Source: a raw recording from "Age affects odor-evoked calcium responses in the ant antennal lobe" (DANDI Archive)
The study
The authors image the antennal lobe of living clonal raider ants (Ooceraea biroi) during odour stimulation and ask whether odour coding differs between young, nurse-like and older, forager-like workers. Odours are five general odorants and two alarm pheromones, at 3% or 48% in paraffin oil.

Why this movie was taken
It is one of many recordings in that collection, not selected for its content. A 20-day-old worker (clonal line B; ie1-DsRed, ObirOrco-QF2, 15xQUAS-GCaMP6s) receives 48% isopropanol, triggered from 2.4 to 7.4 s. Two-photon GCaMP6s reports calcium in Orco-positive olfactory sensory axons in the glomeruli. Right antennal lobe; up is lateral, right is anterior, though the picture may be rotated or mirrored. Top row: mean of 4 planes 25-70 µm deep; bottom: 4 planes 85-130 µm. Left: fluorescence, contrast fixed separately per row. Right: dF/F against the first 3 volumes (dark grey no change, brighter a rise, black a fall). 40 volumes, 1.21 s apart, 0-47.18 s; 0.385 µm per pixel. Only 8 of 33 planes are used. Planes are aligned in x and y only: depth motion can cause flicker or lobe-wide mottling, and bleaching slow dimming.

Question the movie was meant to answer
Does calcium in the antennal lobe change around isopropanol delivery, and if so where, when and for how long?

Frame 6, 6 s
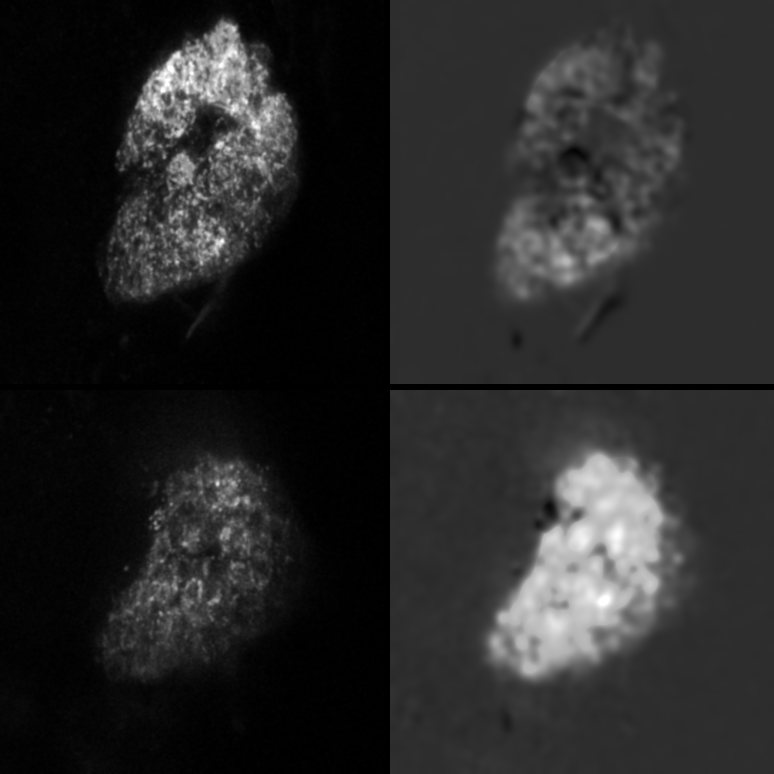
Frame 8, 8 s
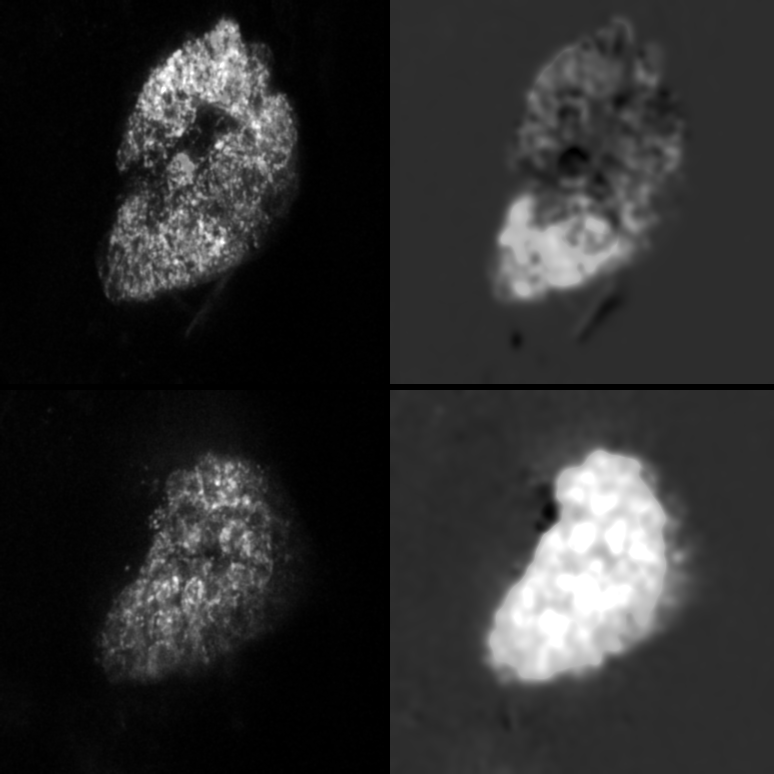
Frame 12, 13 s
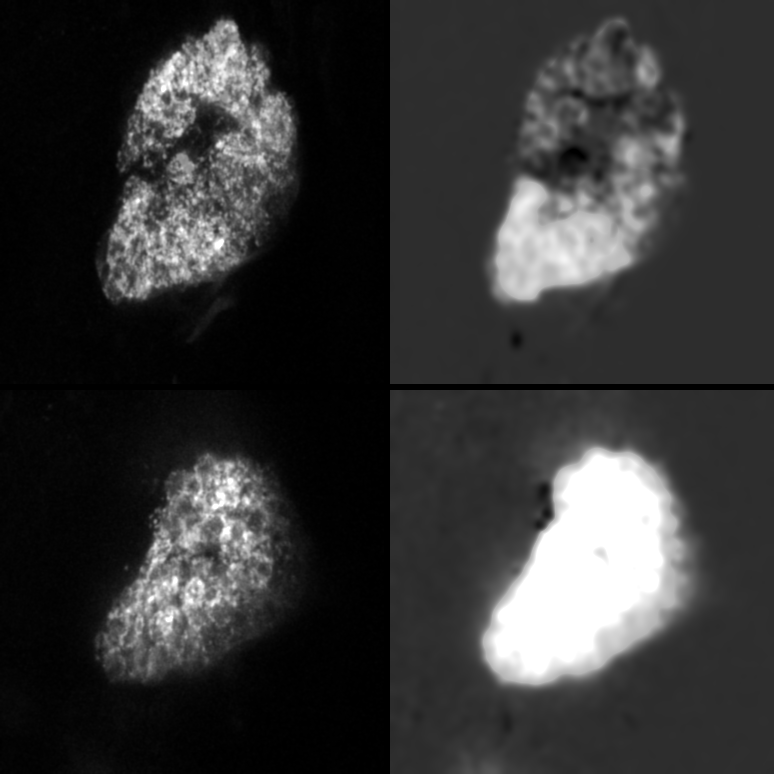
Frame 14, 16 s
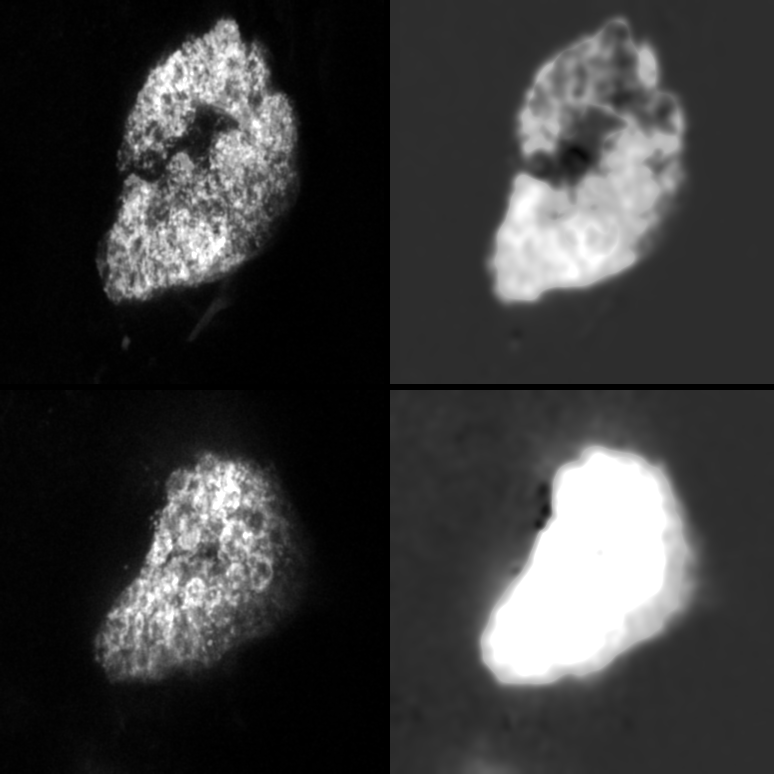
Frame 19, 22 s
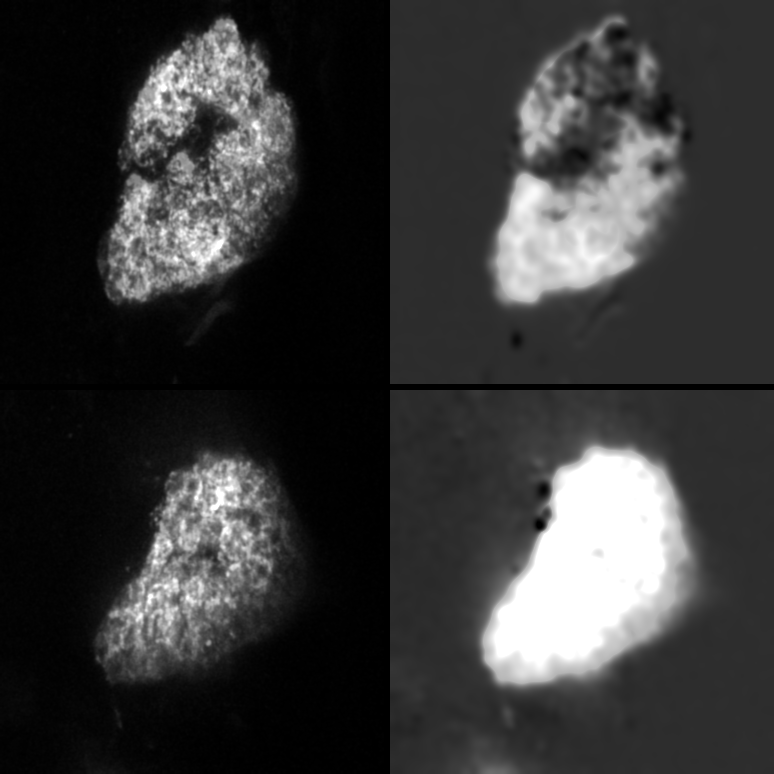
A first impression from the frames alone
Second, lobe-wide calcium surge beginning about 6 s after the odour trigger ended. After the medial and deep terminals had risen, the superficial anterior side brightens abruptly between 13 and 15.7 s and joins the medial territory, and even the lateral axons gain. Recruitment appears to extend from the medial group anteriorly and then laterally. A single 5 s odour pulse does not predict a second step this late. Possible causes, all inferred: a late vapour wave, slow recruitment of less sensitive receptor neurons, excitation or raised extracellular potassium spreading between terminals, or a spreading-depolarisation-like event of the kind known in insect nervous tissue under stress. The notes say this ant's other isopropanol trial lacks the surge, so it is not simply the odour's signature.

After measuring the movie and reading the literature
Late extra calcium rise after isopropanol, one trial
In one of four isopropanol recordings, calcium in the shallow smell-nerve endings of an ant's brain stepped up again about five seconds after the odour trigger ended, with no slow front crossing the lobe; the same ant's other isopropanol trial had no such step, and the cause is untested.

This rests on 1 of 4 isopropanol trials, and its cause could not be tested: there is no vapour trace, antennal recording or depth correction.

Seen: olfactory sensory axons in this young ant respond to 48% isopropanol from about 4.8 s, and calcium keeps rising long after the nominal pulse ends at 7.4 s. The first reader's second surge is real in the shallow planes and weak in the deep ones. Shallow fluorescence gains 3-7% of baseline per frame up to 12.1 s, then 12, 25 and 14%. 59 of 60 shallow patches climb faster than before, 44 of them clearly, and 8 of 11 quiet ones rise over 15%. Deep terminals mostly continue one ramp to 15.7 s; only 21 of 60 speed up clearly.

Could averaging or motion have made it? Each row averages four of 33 planes, and depth was not corrected. The image pattern does change at the step. But equal or larger changes later in the movie bring no comparable rise, and both depth groups brighten together, from +81% to +151% in sum. Motion may sharpen the step; it is unlikely to be all of it. Against my own analysis, a straight-line excess test also flagged the slowing decay, so I dropped it as proof.

The suggested slow spread is not supported. Half-rise times are 14.06±0.38 s shallow and 13.66±0.27 s deep. Synthetic 30 and 60 um/s fronts are recovered clearly, so a slow front such as locust spreading depolarisation, about 30 um/s, is unlikely. A small shallow delay differs from zero, so a front above about 120 um/s remains possible.

The step is absent from the same ant's other isopropanol trial and from two other young ants given isopropanol, and from the ethanol and ethylpyrazine movies: 0 of 5. This trial was unusual before the step: deep responses were already three to four times those of the sister trial from frame 6.

Inferred: the simplest account (about 45%) is a late increase in drive to many antennal neurons, such as lingering vapour or a moved antenna. Hyperexcitation through coupling or potassium, and plain late recruitment, stay at about 20% each.

The nearest paper opened is the source paper, which reports very broad isopropanol responses in young ants and averages frames 9-14 as the peak. Prolonged and off responses are known in fly sensory axons. What is left as new is one late step in one trial, worth a check of the stimulus record before any biology.

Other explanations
1. Network or excitability event: hyperexcitation of sensory neurons through electrical coupling in sensilla or a fast rise in extracellular potassium. About 20%. FOR: broad involvement, about fivefold deep dF/F, slow recovery, 1 of 4 trials; a fast front above about 120 um/s fits the small shallow delay. AGAINST: nothing in the movie separates it from shared odour drive; neurons of many separate sensilla would need to act together.
2. Continued slow ramp plus late recruitment of less sensitive receptors, no new input. About 20%. FOR: the deep planes are nearly a straight ramp to 15.7 s, with 39 of 60 patches not clearly faster. AGAINST: the median shallow slope rises about sixfold at one shared time.
3. Depth motion as the main cause. About 10%. FOR: pattern correlation dips at the step; deep dip at frame 11; only 8 of 33 planes are used and depth was not corrected. AGAINST: equal or larger pattern dips later in the movie come without any comparable rise; both depth groups brighten together. A partial contribution to the step's sharpness is likely.
4. Slow spreading-depolarisation front. About 4%. Locust speed is about 1.8 mm/min (30 um/s); a synthetic 30 um/s front was clearly detected and is not in the data. A front running in depth is not excluded.
5. Light-gain change: less than 1%. Shallow brightening ranges from 10% to 118% and background barely moves.

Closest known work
NEAREST OPENED: PMC11265976, same recordings and odour; very broad responses in young ants. Left as new: only the late step within such a response, in 1 of 4 isopropanol trials.
PMC5960692 (opened): Drosophila sensory axons show on, off and prolonged odour responses, some outlasting the stimulus. Differs: odour- and glomerulus-specific, not a broad late step.
PMC2841603 (opened): ant projection neurons show maxima after odour end and rare complex time courses. Differs: other cell type, other species, shorter times.
PMC13733831 (abstract only): O. biroi pupae near eclosion show rhythmic, sawtooth calcium events engaging sensory neurons of both antennae synchronously. Differs: spontaneous, pupal, rhythmic; here one event after odour in an adult.
PMC6157317 (opened in part): anatomy suggests gap junctions among ant sensillum neurons. Mechanism lead only.
PMC5579280 (opened in part): locust spreading depolarisation, about 1.8 mm/min, slower than the limit here.
PMC12062127 (opened in part): gap junctions and synchrony in fly projection neurons, another cell type.

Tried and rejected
Slow travelling front: 58 and 60 patches, synthetic fronts as positive control; rejected below about 120 um/s medial to lateral. Exchange of signal between depth groups: not supported by summed fluorescence. Motion as sole cause: equal or larger pattern dips elsewhere give no comparable rise. Gain change: rejected. The step as isopropanol's usual signature: 0 of 3 other trials. A strong separate deep surge: clear in only 21 of 60 patches. Straight-line excess as a detector: dropped as unspecific, since it also flags the slowing decay. Bright non-lobe structures were too noisy as a gain control. My late-rise score flagged 36837 only for recovery from the abrupt drop. The Cell 2023 paper I tried to open by a recalled id was not in the open collection.

